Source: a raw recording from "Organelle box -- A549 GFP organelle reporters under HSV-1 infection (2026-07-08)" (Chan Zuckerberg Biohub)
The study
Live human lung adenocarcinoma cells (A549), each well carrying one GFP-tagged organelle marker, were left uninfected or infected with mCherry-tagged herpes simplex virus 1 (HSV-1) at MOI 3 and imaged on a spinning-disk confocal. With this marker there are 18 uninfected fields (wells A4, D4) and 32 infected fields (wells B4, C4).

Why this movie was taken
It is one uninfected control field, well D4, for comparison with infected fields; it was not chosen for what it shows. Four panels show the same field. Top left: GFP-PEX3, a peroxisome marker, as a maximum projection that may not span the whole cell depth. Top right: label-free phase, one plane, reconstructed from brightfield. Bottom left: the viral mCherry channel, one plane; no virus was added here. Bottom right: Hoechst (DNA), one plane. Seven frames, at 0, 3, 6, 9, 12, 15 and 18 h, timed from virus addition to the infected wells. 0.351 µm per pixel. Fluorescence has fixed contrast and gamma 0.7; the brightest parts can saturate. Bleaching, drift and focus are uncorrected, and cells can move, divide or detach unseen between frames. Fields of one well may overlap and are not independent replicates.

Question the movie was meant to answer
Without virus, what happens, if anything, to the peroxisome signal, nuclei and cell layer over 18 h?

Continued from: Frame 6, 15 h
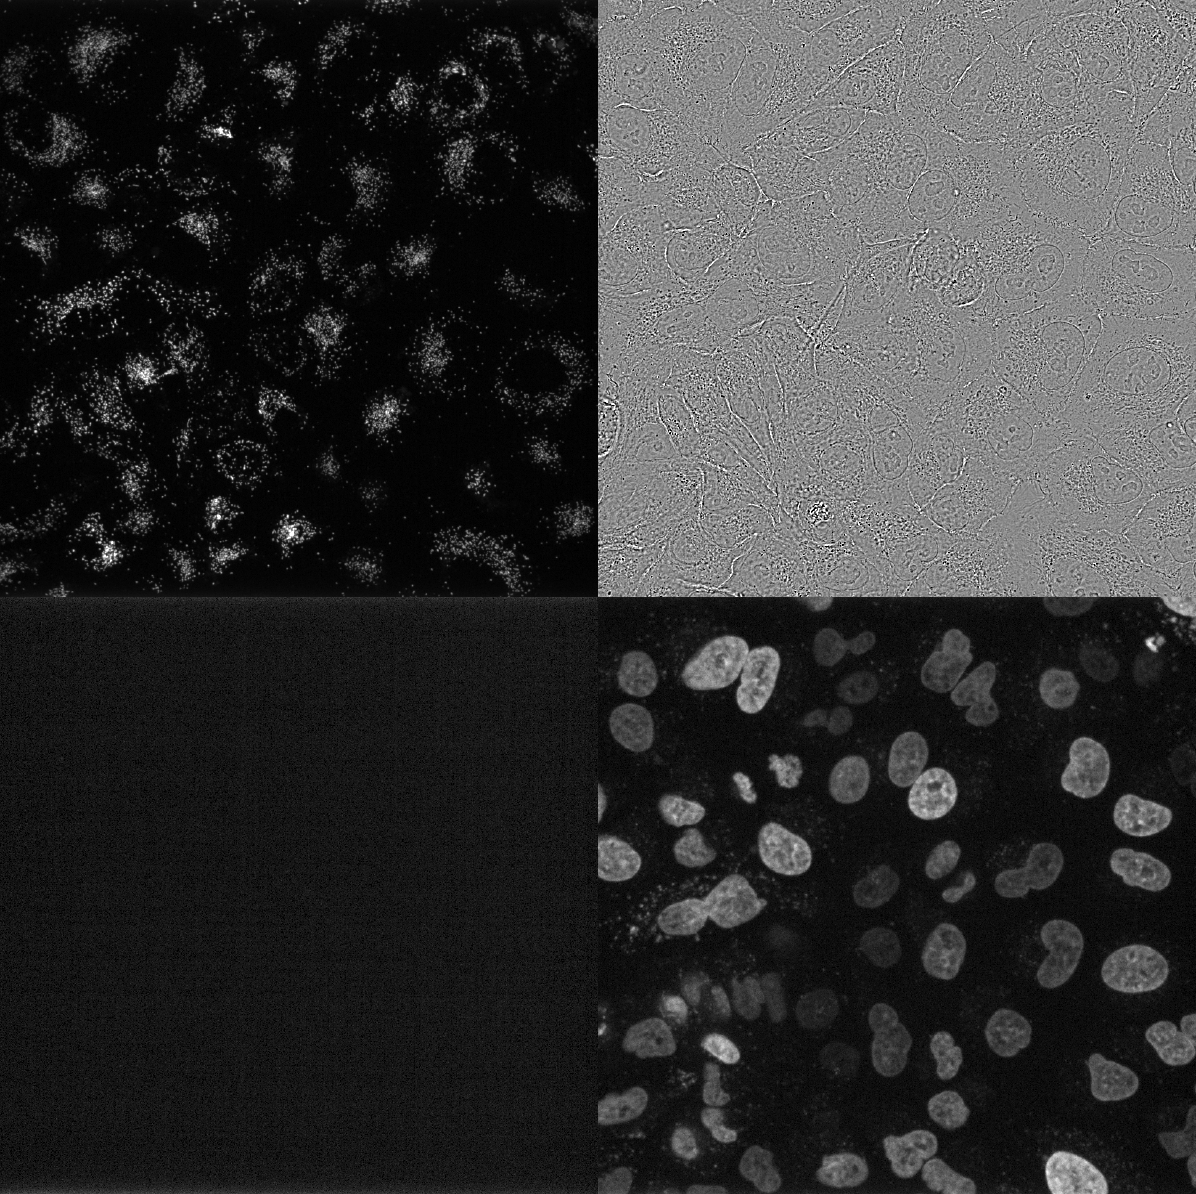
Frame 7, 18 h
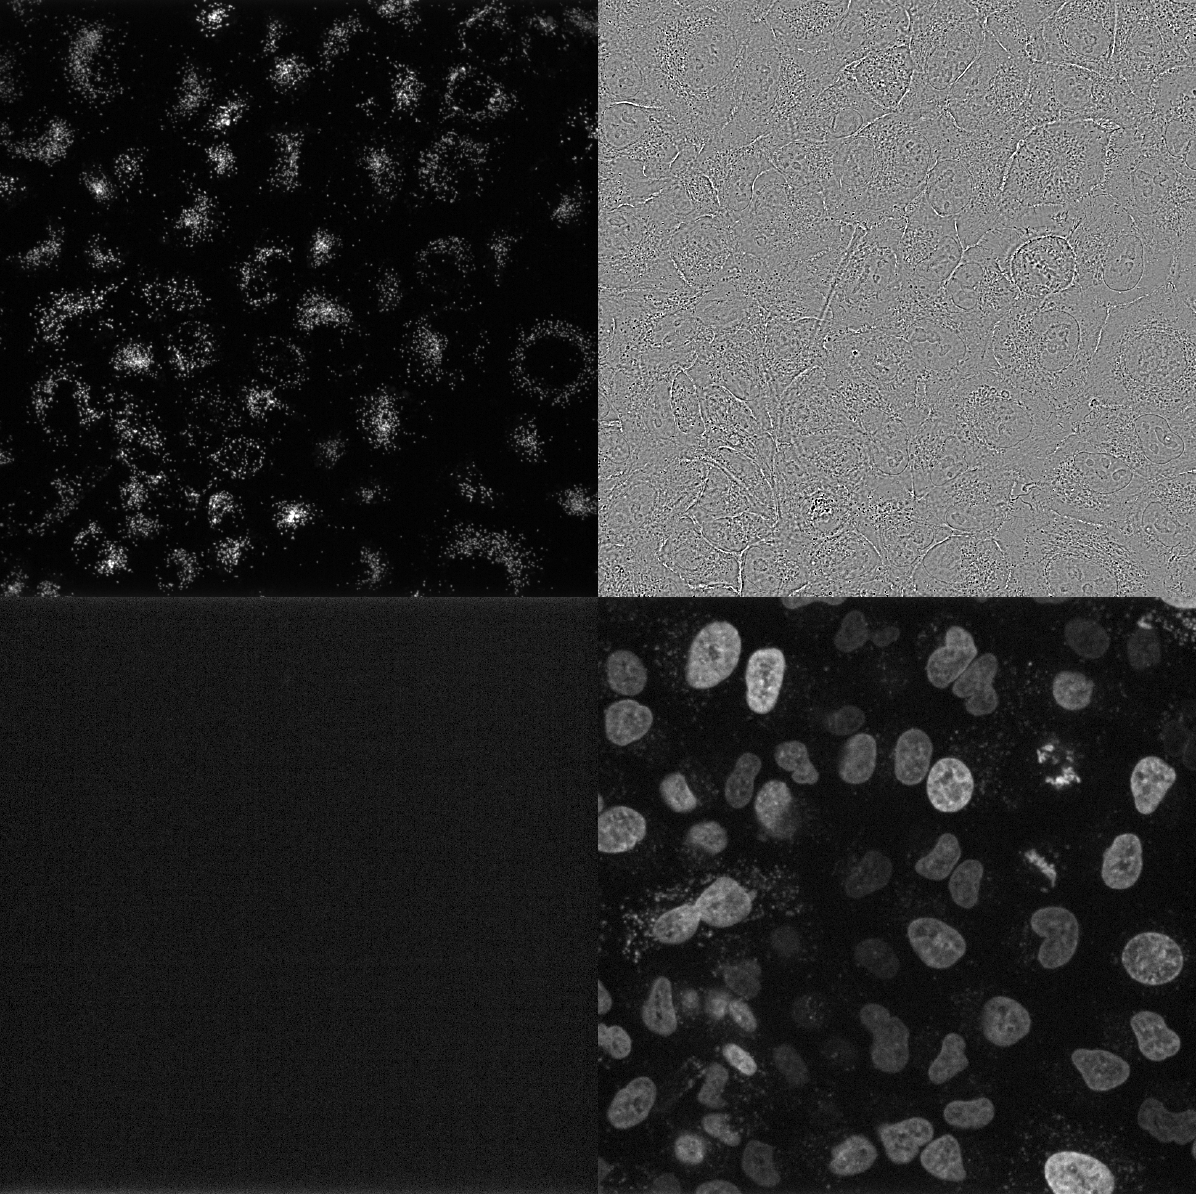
The uninfected sheet is still dividing at the end of the movie. Right of centre, a dumbbell nucleus has become a single metaphase-like plate in a newly rounded cell, so its two lobes did not prevent most chromosomes from gathering together, although a small DNA body lies off the plate. Above it, a notched nucleus has become a broken ring of condensed chromatin in a sharply bordered cell. This is probably prometaphase, perhaps with poorly aligned chromosomes, but its outcome lies beyond the movie. In both cells the compact PEX3 clusters have loosened into separate puncta, but around the plate they are uneven, about 27 on one side and 16 on the other, so equal sharing is not assured in every cell.

Earlier divisions have resolved: the ragged telophase masses at the upper left are now two decondensed nuclei, one lobed, and the rounded pair near the centre has flattened, its nuclei enlarged. The left bilobed nucleus remains joined.

Over 18 h, this field shows gap closure, proliferation and persistent nuclear irregularity. Peroxisomes redistribute as cells divide and reshape, but detectable puncta rise with cell number and stay at roughly 45 to 53 per nucleus, with no sheet-wide loss or clumping. Cells have thus probably made enough peroxisomes to keep pace with division. mCherry stays at background, so these changes occur without virus.

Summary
A549 cells form a motile, proliferating epithelial sheet. From other work, PEX3 helps insert proteins into peroxisomal membranes (PMC10995880), and peroxisomes move on microtubules by kinesin and dynein (PMC5888202). At 0 h the PEX3 puncta sat in juxtanuclear clusters or perinuclear rings, and two gaps broke the sheet. Cells filled both by 3 h, probably mainly by spreading and migrating. Unseen divisions probably occurred by 6 and 9 h: single nuclei were replaced by pairs each carrying about half the Hoechst signal. At 9 h one cell held a broken chromatin ring, read as prometaphase because two similar nuclei replaced it at 12 h. Two more mitotic cells at 12 h had probable daughters by 15 h, when a telophase pair and other new pairs also appeared. At 18 h one cell had a metaphase-like plate and another probable prometaphase chromatin. Peroxisomes scattered as separate puncta in dividing cells, nearly evenly on both sides of the chromatin in two cells at 12 h but unevenly in one at 18 h; probable daughters had their own puncta. Many nuclei were lobed or budded from the start, one pair was joined by a thin, bridge-like DNA thread, and slender nuclei lay beside ridged borders at the lower left by 15 h.

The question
Answered clearly for this field, and consistent in two other control fields. Without virus, the layer closes its gaps (0 to 3 h), stays continuous and proliferates: nuclei rise by eye from the mid-40s at 0 h to the mid-60s at 18 h, though migration and focal plane affect that count. Mitotic chromatin at 9, 12, 15 and 18 h supports division. Irregular nuclei are present throughout, so they are not evidence of infection by themselves. PEX3 redistributes as cells reshape and divide, without sheet-wide loss or clumping: detectable puncta rise from about 2,300 to 3,100, staying near 45 to 53 per nucleus, and field PEX3 light falls less than 10%. The typical punctum dims by about a quarter, which bleaching, focus or dilution among daughters could explain. Another field of this well and one of the other uninfected well also gain nuclei, keep about 43 to 54 puncta per nucleus, and dim similarly. In one infected field, by contrast, PEX3 light falls by about 60% while mCherry rises. These are detectable puncta in a projection, not true peroxisome numbers, and fields of one well are not independent.

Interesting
1. Lobed nuclei enter mitosis, and lobes can reappear afterwards (near the top, 9 to 18 h). Missegregation or faulty envelope reassembly could make the shape recur; in PtK1 cells, chromosomes from micronuclei tend to missegregate again (PMC6505630). The DNA thread at the lower centre (0 to 3 h, with a remnant on one nucleus to 12 h) and the small DNA body off the 18 h plate fit such errors. Fairly confident about division, less about inheritance. Test: image labelled histones, lamin and centromeres every few minutes.

2. Hoechst-positive granules accumulate outside nuclei across the whole field, about four-fold over 18 h, most conspicuously around the left bilobed nucleus, and all three control fields show the rise. This makes a general response to dye or culture likelier than a consequence of that nucleus's shape. They could be dye-laden lysosomes, mitochondrial nucleoids or cytosolic DNA. The bilobed nucleus's origin is uncertain: two separate nuclei with separate PEX3 clusters lay there at 0 h, and a straight line divided it in phase at 6 h, so it may be two nuclei pressed together after fusion. Test: co-stain for LAMP1, TFAM and cGAS, vary dye dose, and track membranes for fusion.

3. Some nuclei stay dim in Hoechst, and a probable daughter pair at 6 h was equally dim. Heritable dye efflux is possible, since A549 side-population cells express more ABCG2 (PMC2234429); focal depth is at least as likely, and halved DNA after division explains part of the dimness. Low confidence. Test: z-stacks with and without an ABCG2 inhibitor.

